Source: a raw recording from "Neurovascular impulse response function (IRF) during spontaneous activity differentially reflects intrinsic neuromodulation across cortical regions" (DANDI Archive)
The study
The authors image the dorsal cortex of awake, head-fixed mice through a wide-field microscope during spontaneous activity, and ask whether the coupling between neuronal activity and blood vessels depends on neuromodulation and arousal, and how it differs across cortical regions.

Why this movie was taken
It is one of many resting recordings, not chosen for what it shows and possibly uneventful. Male Thy1-jRGECO1a mouse with a GRAB-NE sensor; no stimulus. One of two imaged hemispheres, front up, midline at left; black is outside the brain mask. Four simultaneous panels, left to right: neuronal calcium (jRGECO1a dF/F), norepinephrine (GRAB-NE dF/F), total hemoglobin change (blood volume; rises as vessels dilate), deoxyhemoglobin change. Brighter means more; each panel has its own fixed linear scale. In panels 1-2, vessel outlines or dimming as vessels dilate can be artefacts. Processed change-from-baseline data, lightly smoothed, two 10 Hz frames averaged (0.2 s per frame), 0-37.4 s, an excerpt of a longer run. No motion or bleaching correction was added for this clip. Single cells are not resolved; spatial scale not recorded. Recorded behaviour: pupil about 0.17-0.20 of eye diameter, 0.22-0.23 at about 10.5-18 s; whisking low, highest at about 16.5-18 s.

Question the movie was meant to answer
How do calcium, norepinephrine and hemoglobin signals vary over time and across the cortex during spontaneous activity, and how do they relate to one another and to arousal?

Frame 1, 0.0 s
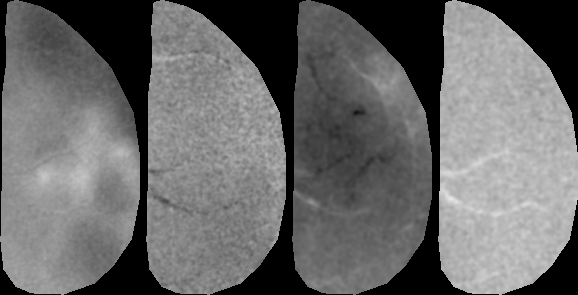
In this awake mouse, excitatory neurons carrying jRGECO1a report population calcium while GRAB-NE reports extracellular norepinephrine, released by widely branching locus coeruleus axons. Beneath both lies the supply system: pial arteries feed penetrating arterioles and capillaries, and veins drain the tissue. From other work, active neurons and their partners dilate arterioles within about a second or two, and the inflow raises total hemoglobin while washing out deoxyhemoglobin. Norepinephrine can constrict vessels and also rises with arousal, so the recording tests whether neurons alone, or neurons plus neuromodulation, set blood volume in each region.

At this moment the cortex is in a low-arousal state, judging by the small pupil and little whisking. Neuronal activity is uneven: calcium is highest in central-to-posterior patches, probably somatosensory and parietal cortex, and lower in anterolateral cortex and in posterolateral, probably visual, territory. Norepinephrine is nearly uniform, with only vessel outlines standing out. Blood volume is low across the medial and central cortex. Of the thin dark branches there, a lateral one is probably a constricted artery, while another follows a deoxyhemoglobin-rich vessel and is more likely a depleted vein. Blood volume is higher anterolaterally. Deoxyhemoglobin is raised in two branches running out from the midline, probably draining veins, consistent with modest flow. Calcium and blood volume do not match here, but one frame cannot separate vascular delay from norepinephrine's influence.

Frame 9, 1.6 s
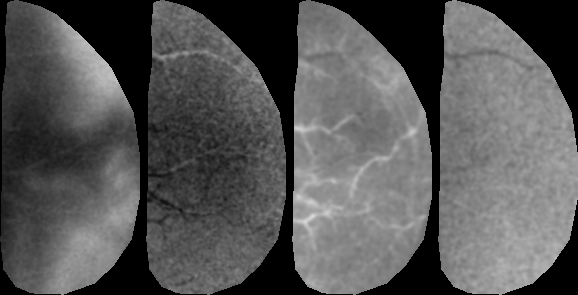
The pial arteries dilate, and fresh blood begins washing deoxyhemoglobin out of the cortex. Until about 1.0 s blood volume changes little; by 1.2 s a branching arterial tree, entering from both the midline and the lateral edge, already stands out, and by 1.6 s volume is also higher in the surrounding tissue. Deoxyhemoglobin falls broadly, and an anterior vein now drops below its surroundings, consistent with inflow outpacing oxygen use.

Neurons change much faster. The hemisphere falls quiet together at 0.2 s and becomes active together at 0.4-0.6 s, strongly in anterolateral, lateral and posterolateral cortex; a central patch stays active to about 1 s. That shared burst precedes the filling by about 0.7 s, so it is a plausible trigger, although falling constrictor drive remains possible. A strong posterolateral burst, probably visual cortex, then peaks near 1.4 s and collapses within 0.2 s, leaving medial cortex quiet; it comes too late to have started the dilation.

GRAB-NE dims broadly. The decline begins at 1.0 s, before blood volume rises, so absorption does not explain its start but probably deepens it afterwards; norepinephrine may be falling.

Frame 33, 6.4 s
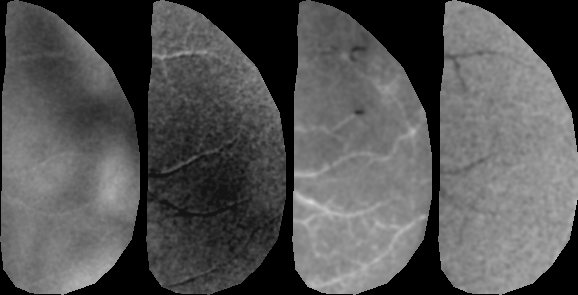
The cortex fills with blood twice, each time after a burst of neuronal activity, and the first rise passes from arteries to veins. Central neurons fire strongly at 2.0-2.2 s, and the arterial tree is fullest near 3.2-3.6 s, a lag of just over a second. By 4.0 s two smooth midline vessels also gain hemoglobin while their deoxyhemoglobin drops sharply, so these are probably veins receiving blood that crossed the tissue with much of its oxygen unused. Arteries then narrow until 5.2-5.4 s and part of the washout is lost.

A sharply bounded central burst at 4.6-4.8 s and a strong posterior, probably visual, burst at 5.0-5.2 s bring a second, smaller filling. Central arteries widen again by 5.6-6.0 s, while posterior arteries are widest near 6.4 s, so each region refills roughly a second after its own neurons fired. This regional order supports local neuronal drive. The veins still hold extra blood at 6.4 s as central arteries narrow, probably because veins drain passively and slowly.

GRAB-NE stays low centrally at 6.4 s although blood volume has eased since 4.0 s, so absorption alone explains this dimming less well; norepinephrine is probably low throughout.

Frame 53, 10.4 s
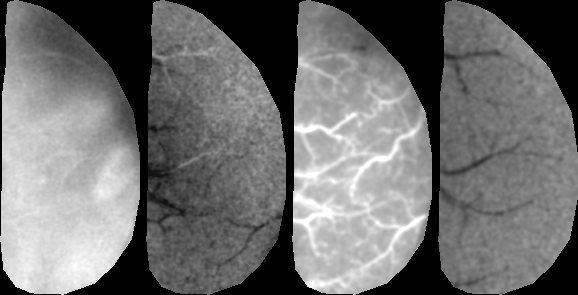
The cortex goes from its quietest state so far to a hemisphere-wide burst of neuronal activity, and the vessels follow. From 7.0 to 8.4 s, calcium falls to scattered patches, lowest at 8.0 s, and most arteries narrow. Deoxyhemoglobin rises, most clearly at 7.8 s when the veins stand above the tissue, so oxygen use is probably outpacing inflow.

Between 8.4 and 9.0 s neurons become active almost everywhere, while blood volume is still low. The arterial tree starts to fill at 9.2-9.4 s and keeps filling through further bursts at 9.4 and 10.4 s; by 10.4 s the veins carry clearly less deoxyhemoglobin, as well-oxygenated blood reaches them. This order fits neurons driving dilation, and a lag of about a second matches that measured between spiking and blood volume in resting awake mice (PMC7758068). Far anterior cortex, where calcium soon subsides, gains least blood.

GRAB-NE remains low and wavers. It sinks to its lowest at 10.2 s as blood fills the cortex, then steps up everywhere within 0.2 s, too fast and too uniform to be read as norepinephrine release. It stays highest laterally and anteriorly, where least blood was gained, so absorption probably shapes this pattern.

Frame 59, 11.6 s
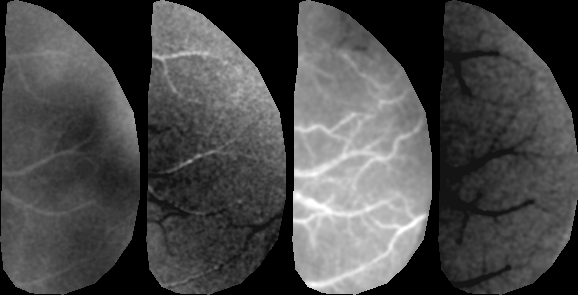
The cortex shuts off its hemisphere-wide burst almost at once, while the blood response runs on. Calcium falls steeply between 10.4 and 10.6 s and stays low centrally and posteriorly, so neurons have probably stopped firing together. Arteries nevertheless keep filling until about 10.8-11.0 s, then narrow by 11.6 s as two midline veins gain hemoglobin. Deoxyhemoglobin keeps dropping, deepest in the veins and medial tissue by 11.4-11.6 s: inflow probably still exceeds the reduced oxygen use. This repeats the artery-to-vein passage of the first cycle, with a stronger washout.

Anterolateral cortex follows its own timing: a small patch becomes active at 10.8-11.0 s, and activity broadens anteriorly by 11.4 s before fading unevenly.

GRAB-NE barely changes. Its small anterior gain, about 0.3% after 10.4 s, is no larger than the sensor's rapid wavering and accompanies falling anterior blood volume after 11.0 s, while central cortex stays low where blood volume is greatest. Norepinephrine release is therefore not shown yet, even as the pupil begins to widen. The bright vein outlines in both sensors probably reflect lost deoxyhemoglobin absorption, so hemodynamics may still shape this regional contrast.

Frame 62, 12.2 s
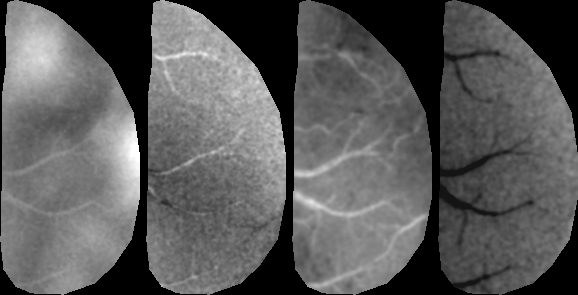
The cortex empties its arteries while two separate neuronal populations start firing. The arterial tree and its fine side branches fade through 12.2 s, fastest in the last 0.2 s, while the two large midline veins keep their extra blood and low deoxyhemoglobin. Tissue deoxyhemoglobin climbs meanwhile, so inflow is probably no longer exceeding oxygen use, and the veins still carry the well-oxygenated blood that entered earlier.

Calcium first rises in a lateral patch at 11.8 s while central cortex falls to its lowest near 12.0 s. By 12.2 s anteromedial, probably frontal motor, cortex and lateral, probably somatosensory, cortex are strongly active, with a quieter band between them. Blood volume there is still falling, as expected if these vessels are answering earlier quiet; a local refill about a second later would support neuronal drive.

GRAB-NE brightens by 12.2 s but wavers on the way, and its dark posterior branches fade as the arteries narrow. Reduced absorption therefore probably contributes, and further norepinephrine release remains uncertain.

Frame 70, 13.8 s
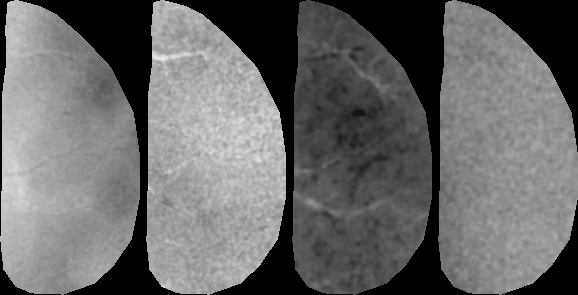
The cortex's arteries constrict past their level at the start of the recording, and the oxygen washout ends. Blood volume falls steadily, most in central cortex, where a branching vessel becomes darker than its surroundings by 13.6-13.8 s with no counterpart in deoxyhemoglobin, so it is probably a narrowed artery. The veins lose their oxygen-rich signature by 13.8 s but keep some extra blood.

The frontal and lateral bursts fade by 12.8 s, and neither region refills broadly a second later, so the local response anticipated earlier does not appear. The bursts may have been too brief, or a constrictor influence may have overridden them.

Norepinephrine is a candidate: GRAB-NE brightens by 12.8 s and is widely high at 13.8 s, while the pupil is wider than before. Lost blood absorption contributes, but the sensor dips after 12.8 s and stays level to 13.6 s even as blood volume keeps falling, so absorption is not the whole signal.

Neurons briefly fall silent together in a large, sharply bounded central area at 13.4 s, then rebound: a posterolateral, probably visual, burst at 13.6 s gives way to broad activity strongest near the midline, too recent to judge its vascular effect. Such shared off-on swings suggest the cortex is still firing in a synchronized, low-arousal mode.

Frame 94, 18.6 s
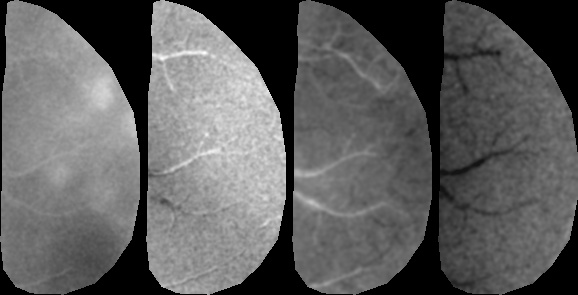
The cortex swings from deep constriction to a strong oxygen washout, second only to that near 11.5 s, after neurons and norepinephrine surge together. After the broad activity at 13.8 s, blood volume recovers only slightly by 14.4 s. Calcium then falls, central arteries narrow, and by 16.2 s deoxyhemoglobin peaks in tissue and veins: oxygen use probably outpaces inflow. GRAB-NE only wavers around a steady level until 16.8 s, so this constriction is better explained by neuronal quiet, or by a delayed effect of the earlier norepinephrine rise, than by a new one.

At 17.0 s, during the strongest whisking of this excerpt, a large central, probably sensorimotor, burst begins while arteries and the central vein are still depleted, and activity stays high to 18.6 s. Tissue and veins regain blood steeply by 18.0-18.2 s. The smooth midline veins stand out, whereas the arteries only return to about tissue level, unlike the bright arterial tree of the earlier filling. By 18.6 s deoxyhemoglobin is deeply washed out, so flow probably rose without much arterial widening.

GRAB-NE steps up at 17.0 s and stays high to 18.0 s despite this refilling, supporting real release. Its bright anterior outline at 17.0 s lies on a vein then short of blood, so absorption may explain it.

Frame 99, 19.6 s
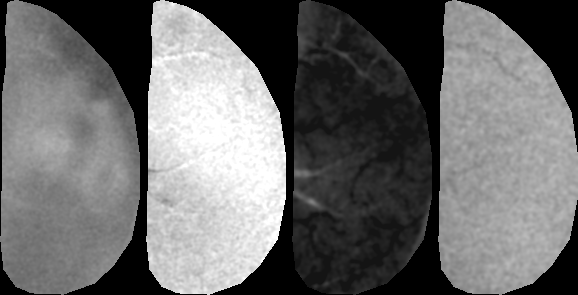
The cortex's arteries constrict sharply, ending the oxygen washout within about a second. Blood volume falls almost everywhere, fastest after 19.2 s, and by 19.4-19.6 s branching arteries stand out darker than the tissue. The two midline veins still hold blood near their outlets, while their low-deoxyhemoglobin signature disappears by 19.4 s and tissue deoxyhemoglobin climbs, so inflow probably no longer exceeds oxygen use. An anterolateral vessel keeps its extra blood and stays low in deoxyhemoglobin, so it may be an artery that narrows less.

Neurons are not simply silent: a strong lateral, probably somatosensory, burst peaks at 19.4 s and collapses by 19.6 s, too late to show a vascular effect. Fading dilation after the 17.0 s burst, plus delayed constriction by norepinephrine, could explain the fall.

GRAB-NE is brightest centrally at 19.6 s, partly from lost blood absorption. It dims between 19.0 and 19.2 s, probably too fast for norepinephrine clearance, so its earlier rapid wavering is weak evidence for release.

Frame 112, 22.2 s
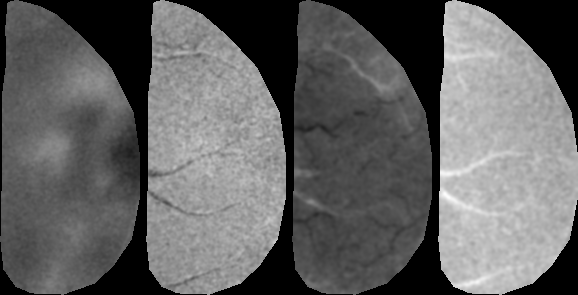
The cortex pays the oxygen cost of its constriction, then begins to recover. With arteries still narrow, deoxyhemoglobin rises in the veins by 20.0 s and floods veins and tissue by 20.8-21.4 s, as oxygen use probably outpaces inflow. Blood volume then creeps up and deoxyhemoglobin falls by 22.2 s, although branching, probably arterial, vessels in central and posterior cortex remain narrow. The anterolateral vessel keeps extra blood without a clear matching deoxyhemoglobin rise, still consistent with an artery.

Neurons offer no single hemisphere-wide trigger. Activity shifts from anterolateral cortex at 20.4 s to a narrow lateral strip at 21.4 s, back anterolaterally at 21.8 s, then includes a central patch at 22.2 s. These local bursts, or easing noradrenergic constriction, could drive the slow refill.

GRAB-NE dims broadly, most by 21.4 s. Its dark outlines mirror deoxyhemoglobin-rich veins, so absorption contributes, but the tissue stays dim as deoxyhemoglobin falls, while blood volume has risen only modestly. Norepinephrine probably declined, consistent with the pupil's earlier narrowing.

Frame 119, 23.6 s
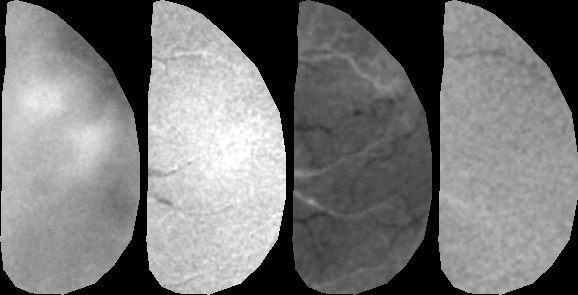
The cortex restores its oxygen balance before its arteries reopen, while neurons and probably norepinephrine enter a new active phase. Deoxyhemoglobin falls quickly to 22.8 s and then levels off, and the anterior vein drops below the tissue from 22.6 s, clearly so by 23.2 s. The midline veins gain some blood, unsteadily, yet tissue blood volume barely changes and branching central and posterior arteries stay narrow. The refill suggested earlier has therefore stalled; faster flow without much extra volume, or lower oxygen use, could explain the clearing.

Neuronal activity jumps from anterolateral cortex at 22.4 s to lateral and posterolateral patches at 22.6 s. It then builds into a frontal-to-lateral, probably motor and somatosensory, band from 23.0 s, too recent for a full vascular response.

GRAB-NE climbs after 22.6 s, strongest in central-lateral cortex at 23.6 s. Nearly steady hemoglobin after 22.8 s makes absorption an incomplete explanation, so norepinephrine release is likely, although the pupil has narrowed again. The climb is uneven, back near its start at 23.2 s, and runs alongside calcium, so wavering or optical crosstalk may add to it.

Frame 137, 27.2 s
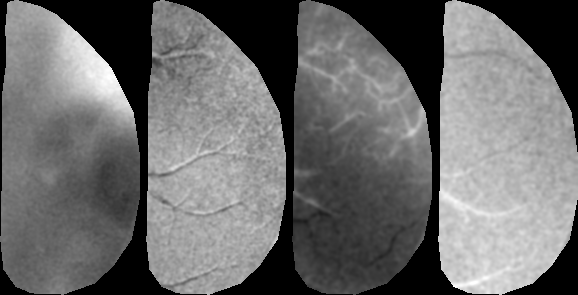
Anterior cortex refills its arteries while posterior cortex stays constricted, the clearest regional split so far. The frontal-to-lateral burst near 23.6 s is followed by a modest refill at 24.2 s and an oxygen washout by 24.8 s, supporting weak, delayed coupling. Arteries then narrow almost everywhere by 25.4-25.6 s, and deoxyhemoglobin floods the veins by 26.0 s.

Neurons in frontal and lateral, probably motor and somatosensory, cortex become active at 25.0 s and fire strongly, in repeated bursts, to 26.6 s. About a second after their onset the tissue and then the arterial tree above them begin to fill; by 27.2 s the tree stands out sharply and the anterior vein drops below the tissue. Posterior cortex, with less calcium, keeps narrow arteries and deoxyhemoglobin-rich veins, so local activity probably sets the pattern. The anterolateral burst at 27.2 s is too recent to judge.

GRAB-NE dims after 26.0 s, most anteriorly, where refilling blood absorbs more light. Smaller posterior dimming with little refilling suggests falling norepinephrine, which may ease constriction.

The anterolateral vessel loses contrast near 26.2 s only while tissue around it fills, and regains it by 27.0 s. With its weak deoxyhemoglobin signal, it still resembles an artery more than a vein.

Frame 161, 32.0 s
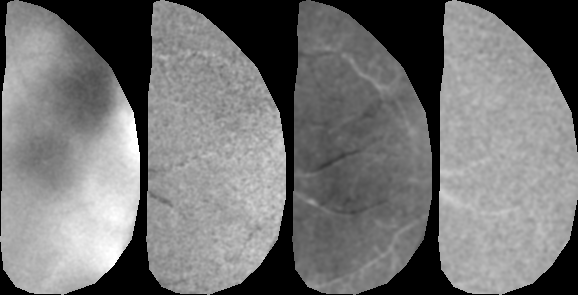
The cortex drains its anterior refill, constricts widely, then begins to refill posteriorly, reversing the earlier regional split. Anterior arteries are widest at 27.6 s and half faded by 29.0 s, but anterior tissue keeps its blood until 29.2 s while the anterior vein's deoxyhemoglobin falls to its lowest at 29.4 s, as well-oxygenated blood passes through. Blood volume then drops across the hemisphere by 29.8 s, and deoxyhemoglobin rises to a plateau near 31.2 s, probably as inflow lags oxygen use. By 32.0 s the tortuous central arteries regain volume, yet two smooth midline veins are now depleted: constriction, too, reaches the veins late.

Posterior, probably visual, neurons are active from 30.6 s and more strongly at 31.2 s; the posterior arterial tree switches from narrowed to filling between 31.2 and 32.0 s, supporting local coupling. At 31.6 s nearly the whole hemisphere fires together, central cortex included, while its arteries are still narrow, and strong posterolateral activity continues to 32.0 s. These bursts are too recent for a full vascular response.

GRAB-NE brightens by 29.8 s as blood volume falls, not clearly before it, so lost absorption contributes and any norepinephrine rise is uncertain. Its brief anterior dimming at 31.2 s is no larger than its rapid wavering.

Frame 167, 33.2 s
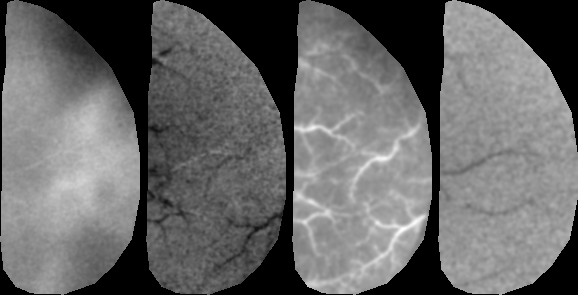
The cortex dilates its arteries almost everywhere, and freshly oxygenated blood reaches the veins within a second. The central, medial and lateral trees fill steeply from 32.0 to 32.8 s, then nearly plateau. Oxygen washout appears along the central vein by 32.6-32.8 s and at its midline outlet by 33.2 s, consistent with drainage toward the midline. Both midline veins also lose their earlier blood depletion.

Neuronal drive is a sufficient explanation for this filling. The hemisphere-wide burst at 31.6 s precedes the steep rise by about half a second, in central as well as posterolateral cortex, and the pause in central neurons at 32.2 s simply falls between bursts. A second widespread burst at 32.6 s probably helps sustain the dilation. Spread along artery walls or relief from constriction could add to it but is not required. Anterolateral neurons stay quietest, and far anterior tissue gains least blood, consistent with local coupling.

GRAB-NE dims unevenly to a low at 33.2 s. Its dark arterial outlines show that absorption contributes, but tissue darkens further after blood volume plateaus, so norepinephrine may also be falling.

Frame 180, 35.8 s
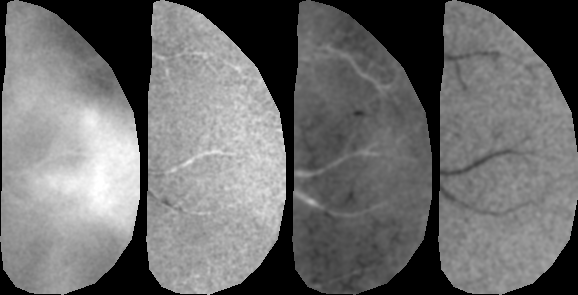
The cortex drains its widespread arterial filling and constricts, while well-oxygenated blood passes on into the veins. Arteries stay wide to 34.0 s, ease by 34.4 s, then narrow quickly. Posterior branches fade first, and by 35.8 s central and medial tissue is depleted while the midline veins hold extra blood. Anterior cortex runs late: its vein is richer in deoxyhemoglobin than the tissue at 34.2-34.6 s, when the central and posterior veins are already washed out, fitting the quiet anterolateral neurons and weak anterior filling before it. Deoxyhemoglobin is lowest everywhere at 35.4 s, most sharply in the veins, and climbs by 35.8 s as inflow declines.

Neurons fire broadly at 33.6 s, but this burst does not sustain the dilation. Activity contracts to a central patch by 34.4 s, then to a narrow lateral strip by 35.2-35.4 s, so vasodilator drive probably fell. The strong lateral burst at 35.8 s is too recent to affect vessels.

GRAB-NE brightens from 33.6 to 34.4 s, before much blood is lost and as calcium falls, so norepinephrine may contribute to the constriction. Its dip at 35.0 s, despite falling blood volume, keeps this tentative; later brightening partly reflects lost absorption.

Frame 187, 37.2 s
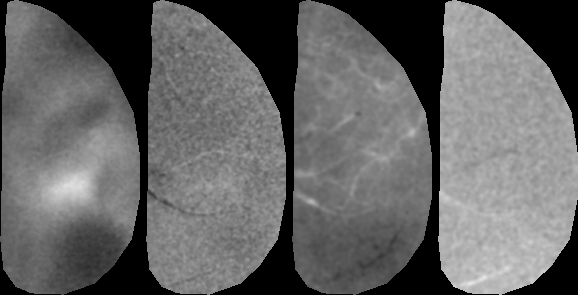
The cortex refills its anterior, central and lateral arteries ahead of its posterior ones, reopening the anterior-posterior split. Arteries are still narrow at 36.2 s; blood volume begins rising by 36.4 s, and a branching tree stands out laterally and centrally by 36.8-37.2 s. This follows the burst at 35.8 s, strong in lateral and central cortex, by about a second, supporting neuronal drive. Posterolateral, probably visual, neurons are among the quietest from 36.0 to 36.4 s. Posterior tissue regains blood more slowly and from a lower level, and at 37.2 s the lateral part of its dark branch is still a narrow artery, while the medial part follows a deoxyhemoglobin-rich vein and is probably that vein, depleted. The strong central burst at 37.0 s, already shrinking at 37.2 s, comes too late to have started the filling.

Veins lose their oxygen-rich signature by 36.2 s, and tissue deoxyhemoglobin, after climbing from the earlier constriction, levels off. By 37.2 s the posterior vein is rich in deoxyhemoglobin, while the central vein is slightly below its surroundings, so venous oxygen follows the regional inflow.

GRAB-NE dims in step with the refilling and is lowest anteriorly, though central cortex dims about as much. Absorption therefore explains much of it, and a fall in norepinephrine remains uncertain.

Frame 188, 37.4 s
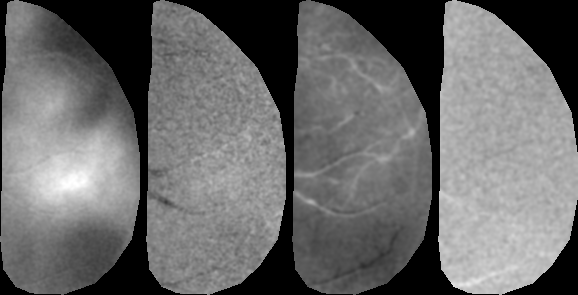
The cortex reignites the central, probably parietal-somatosensory, burst instead of ending it. Calcium brightens there and spreads medially, laterally and forward within 0.2 s, back to about its strength at 37.0 s, while anterolateral neurons become quieter. Spread through corticocortical or thalamocortical connections is plausible, and the surge is too recent to explain vascular changes now.

The vessels show no sustained change over this step. The two midline veins look sharper, but they looked as sharp at 37.0 s, so pulsation or slight tissue movement explains this better than newly arrived blood. Posterior tissue still holds less blood than the rest, and its deoxyhemoglobin-rich vein persists, so the anterior-posterior split continues. GRAB-NE brightens slightly in central cortex beneath the calcium surge; a change this small and fast is within the sensor's wavering and could include optical crosstalk, so it does not show release. Its central vein outline fades along with that vein's low-deoxyhemoglobin contrast, consistent with absorption rather than norepinephrine.

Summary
Awake mouse cortex couples three systems: neurons firing in shifting regional patterns, norepinephrine from brainstem axons, and arteries that fill and narrow before draining into veins. Calcium changed within 0.2 s, while blood followed over about one to several seconds. For the first 12 s GRAB-NE was mostly low, calcium swung up and down over much of the hemisphere, and bursts were followed by arterial filling near 3.4, 6 and 10.8 s. By 11.4 s the veins carried strikingly little deoxyhemoglobin, so inflow probably exceeded oxygen use. GRAB-NE then climbed to a peak near 20 s as blood volume fell, calcium swings shrank to about half, and the pupil widened only to the run's median. At 17.0 s, during this excerpt's strongest (still modest) whisking, neurons and GRAB-NE surged together, followed by washout at 18.6 s, widespread blood loss at 19.6 s and a deoxyhemoglobin rebound at 20.8-21.4 s. Later changes were more regional: anterior refilling at 27.2 s, posterior filling by 32.0 s, widespread dilation by 32.8 s after a hemisphere-wide burst at 31.6 s, and refilling that lagged posteriorly at 37.2-37.4 s. The last calcium surge came too late to judge its vascular effect.

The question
The movie answers this partly. Calcium is fast and patchy. Hemoglobin is slower and organized by vessels, with deoxyhemoglobin generally falling as inflow rises. Calcium best predicted blood volume 0.8-1.2 s later (correlation about 0.4 overall, 0.55 posterolaterally), close to the 1.2 s known from resting awake mice (PMC7758068). Bursts led filling at 0.4-1.2, 8.6-9.4, 25.0-26.0, 31.6-32.2 and 35.8-36.8 s, but those at 12.2 s brought no broad refill. GRAB-NE opposed blood volume at nearly zero lag (correlation -0.76). That fits constriction by norepinephrine, but also absorption by blood, which can mimic much of a GRAB response in cortex (PMC12119086). Its rise at 17.0-18.0 s, while blood volume also rose, best supports real release. Its changes within a second are mostly shared wavering and should not be read as release. One short excerpt and one modest arousal episode prevent separating norepinephrine's influence from neuronal drive.

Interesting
1. Blood volume repeatedly rose and fell, every 3-7 s (peaks near 3.4, 6, 11, 18, 24, 29 and 33 s). This could be intrinsic vasomotion entrained by neurons. The recurrence is clear, its origin uncertain. Spectral analysis of longer runs, and silencing local neurons while tracking arterial diameter, would test it.

2. Hemisphere-wide calcium swings were large when GRAB-NE was low (0-12 s), small when it was high (19-30 s), and large again as it fell after 30 s. Norepinephrine is known to desynchronize cortex (PMC10089924), so the mouse may have drifted from a drowsy state toward alertness and back. A second run of this mouse shows the same relation, a third more weakly, and one run of another mouse does not. Confidence is moderate for the pattern, low for the cause; EEG, and locus coeruleus silencing, would test it.

3. The two strongest washouts differed: near 11 s the arterial tree filled brightly, but at 18 s, with GRAB-NE high, veins and flow recovered while arteries barely rose above tissue level. Together with the missing refill after the 12.2 s bursts, this could mean noradrenergic tone limits arterial widening. Confidence is low. Matched bursts with adrenergic receptors blocked, arterial diameter measured directly, and absorption-corrected GRAB-NE would test this.

